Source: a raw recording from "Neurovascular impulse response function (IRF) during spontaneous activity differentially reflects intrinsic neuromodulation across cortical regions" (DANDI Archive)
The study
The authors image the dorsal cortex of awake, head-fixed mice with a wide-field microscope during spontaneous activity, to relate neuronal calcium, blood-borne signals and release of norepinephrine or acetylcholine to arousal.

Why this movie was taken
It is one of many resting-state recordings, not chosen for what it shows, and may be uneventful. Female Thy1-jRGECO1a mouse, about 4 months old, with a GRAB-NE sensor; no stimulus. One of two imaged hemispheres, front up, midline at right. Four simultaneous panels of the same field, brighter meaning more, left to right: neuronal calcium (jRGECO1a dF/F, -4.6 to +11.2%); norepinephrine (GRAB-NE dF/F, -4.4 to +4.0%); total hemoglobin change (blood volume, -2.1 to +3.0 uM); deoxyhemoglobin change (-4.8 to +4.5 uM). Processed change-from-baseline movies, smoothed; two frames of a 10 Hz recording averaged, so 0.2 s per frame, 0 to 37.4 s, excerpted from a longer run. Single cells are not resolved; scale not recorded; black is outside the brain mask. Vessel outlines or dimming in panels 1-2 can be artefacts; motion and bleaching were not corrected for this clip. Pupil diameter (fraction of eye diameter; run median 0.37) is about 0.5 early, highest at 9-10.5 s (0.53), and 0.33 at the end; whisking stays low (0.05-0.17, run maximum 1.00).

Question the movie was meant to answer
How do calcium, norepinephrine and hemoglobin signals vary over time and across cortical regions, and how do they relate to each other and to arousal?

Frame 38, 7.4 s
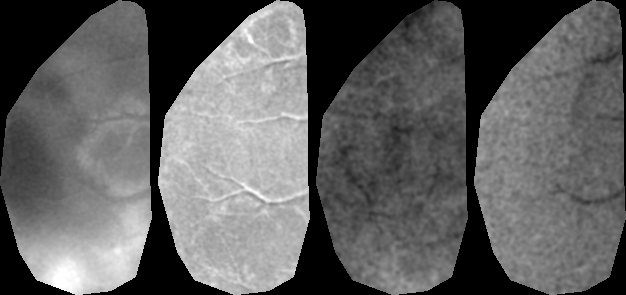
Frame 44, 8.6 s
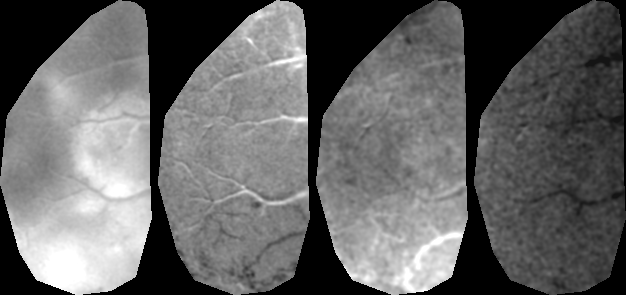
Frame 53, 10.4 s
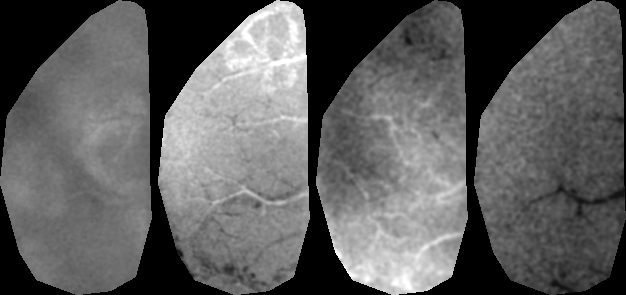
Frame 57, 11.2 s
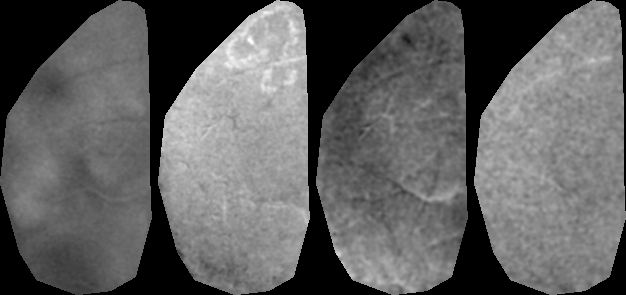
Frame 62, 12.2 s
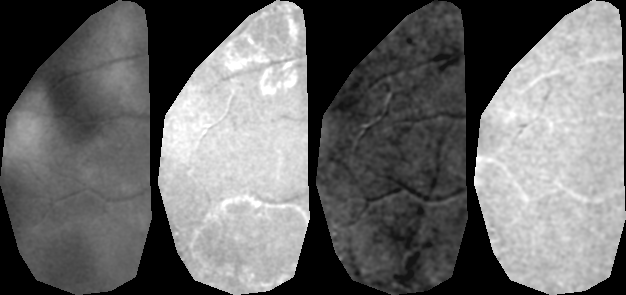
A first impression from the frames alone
Two near-identical posterior bursts 20 s apart have different outcomes: one precedes a whole-cortex burst, the other stays regional. Seen: the bursts at 7.4-7.6 s and 27.4-27.6 s share the same layout, including a strong posterior edge, a raised posteromedial strip with the same small focus, and medial co-activation. About a second after the first, with the pupil near its widest, nearly the whole sheet fires. After the second, with a narrower pupil, calcium is near baseline by 28.4 s. Inference: a stereotyped posterior motif may spread or stay confined according to arousal. Alternatively, the large burst had its own cause, such as movement or ascending arousal drive, and the succession was chance.

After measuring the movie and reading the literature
Repeated posterior burst; whole-cortex burst has different pattern
A patch at the back of a resting mouse's cortex lit up twice in almost the same pattern, and the whole-cortex burst that followed only the first looks mostly like a differently shaped event on top of it, so the two recordings do not show that arousal lets the patch spread.

What could not be tested comes first. Whether arousal decides the outcome of a posterior burst needs many bursts over whole runs with body movement recorded; only 37 s excerpts without it are available.

What is seen. Twice, 20 s apart, the posterior cortex of this mouse lit up in almost the same pattern. The maps at 7.6 and 27.6 s are the best-matching pair in the movie (r 0.96), down to small foci. After the first, at 8.6-9.8 s, 93-99% of the sheet rose more than 2% above its median; the second had faded by 28.4 s. The first burst lasted longer, weaker copies occur elsewhere, and pupil at the second was at the run median, not narrow. The sheet-wide burst is about 10% in medial and posterior cortex but about 4% in front and at the side. Blood signals do not explain it.

Did the motif spread? Mostly not, on this evidence. All regions reach half-rise within about 0.1 s, below the frame time. The pattern added by frames 45-47 is unlike the motif (r -0.03) and like the burst in another run of this mouse (r 0.90), the best match of 181 increments. A third run has a burst of similar shape (0.71-0.78). Of 8 motif onsets in three runs, 1 preceded a sheet-wide burst: 1 of 7 with pupil above the median. Later global activity is not reliably above shuffled times (p=0.17).

What goes against this. The first frame of the step resembles the motif (0.64) more than the other burst (0.52), so posterior cortex re-fired as the medial event began. The full burst map correlates 0.78 with the motif. In another mouse, 2 of 4 sheet-wide episodes follow motif-like frames, at narrow pupil. Some coupling, or a shared trigger, is therefore open.

My reading, about 65% likely, is a recurring posterior motif overlaid by a medially centred, sheet-wide event of different shape. The claim covers this one mouse. Area names (visual, limb and trunk) and the driver of the medial event are inferred.

Processing. Two-frame averaging could hide a fast spread, and the excerpt limits counts; neither could create the repeated pattern.

Literature. The record and abstract do not mention this; the paper was not found. Recurring spontaneous motifs are known (PMC5328594), as are arousal effects that differ by area (PMC5883328) and state-dependent propagation under anesthesia (PMC9722264). What remains is an instance of a known kind; arousal-gated spread is not supported.

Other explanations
1. Motif spreads or stays confined according to arousal (first reader): about 10%. For: pupil 0.47-0.49 and anterior NE +1.25 before the first, 0.37 and -0.91 before the second; motif-like re-firing at frame 44; mean later global maximum over 8 onsets 2.40 versus null 1.63. Against: that difference is not significant (p=0.17, a check, low power); 6 of 7 above-median-pupil onsets had no sheet-wide burst; no resolvable front; the added pattern is not the motif.
2. Shared trigger: arousal or movement produces both motif and medial event: about 20%. For: simultaneous step in disc and posterior cortex. Motor calcium rose before the first posterior burst, lateral cortex before the second, so contexts differed beyond pupil. Whisking bins low (0.15-0.17), body movement unknown.
3. Hemodynamic leakage: HbR falls about 3 uM during the burst; calcium-HbR r -0.62 at zero lag. Against: HbR equally low at frames 8-11 with calcium 0.7-1.9%; calcium down to 1.6 at 10.2 s with HbR still -2.6; survives regression. May inflate front and lateral areas; as whole cause under 3%.
4. Brain motion: emboss energy 0.33-0.43 in the burst, at the upper end of the 5-95% range 0.23-0.42, so some motion is possible, but it draws vessel edges, not smooth 4-10% fields. Under 2% as cause; it could mark a body movement.
5. Duplicate or spliced frames: minimum interframe difference 0.36. Rejected.

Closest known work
Nearest opened: PMC5328594: spontaneous activity in awake and anesthetized mice as a source of diverse cortical motifs, linked to intracortical projections. Same: recurring mesoscale motifs. Differs: spike-triggered maps, no pupil-conditioned outcome. Left as new: only this posterior motif's recurrence in this mouse, with and without a sheet-wide burst.
PMC9722264 (opened): slow-wave versus persistent state, under anesthesia or sedation, sets propagation; a primary sensory response precedes a global wave in slow-wave state. Differs: anesthesia; propagation, not resolved here.
PMC5883328 (opened): arousal depolarizes then hyperpolarizes V1 and limb sensorimotor cortex, and only hyperpolarizes barrel cortex and LM. Same: arousal-linked, area-specific activity. Differs: voltage, no motif outcome.
PMC11177117 (opened): four-colour imaging with jRGECO1a, GRAB-ACh, pupil; instrument paper.
PMC12828892 (opened): pupil dilation and EEG with LC stimulation; no widefield motif.
PMC10991327 (opened, search words not found; abstract only): spontaneous waves by cell type.
PMC11136495 and PMC10238096 (not opened; abstracts): local and global motifs; noradrenergic axons track pupil.
PMC3928052 (unavailable).

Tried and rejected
Propagation by half-rise timing: no lag resolved; some pixels gave undefined values, so the 5th percentile and position correlation were unusable. Motif predicting later global activity: not significant, p=0.17. Windows for the added pattern: first single frame looks motif-like (0.64), later windows do not. Linear fits of each frame by motif plus other6 burst: motif weight re-rises from 0.55 to 0.87 at frame 44 as burst weight rises from 0.15 to 0.40; R2 0.73-0.90 at frames 43-50. Hemodynamic leakage, motion and duplicate frames as whole causes: rejected. Processing: two-frame averaging hides lags under 0.2 s; 1 px smoothing cannot create these patterns; only burst peaks clip (at most 17% of pixels), which can flatten pattern comparisons slightly; the 37 s excerpt limits counts and cuts other5's burst at its start. A side lead not pursued: posterior blood-volume peaks nearly equal (2.84, 2.94 uM) despite calcium integrals of 23.5 and 8.1 over unequal windows. Source paper not found; no body-movement data.

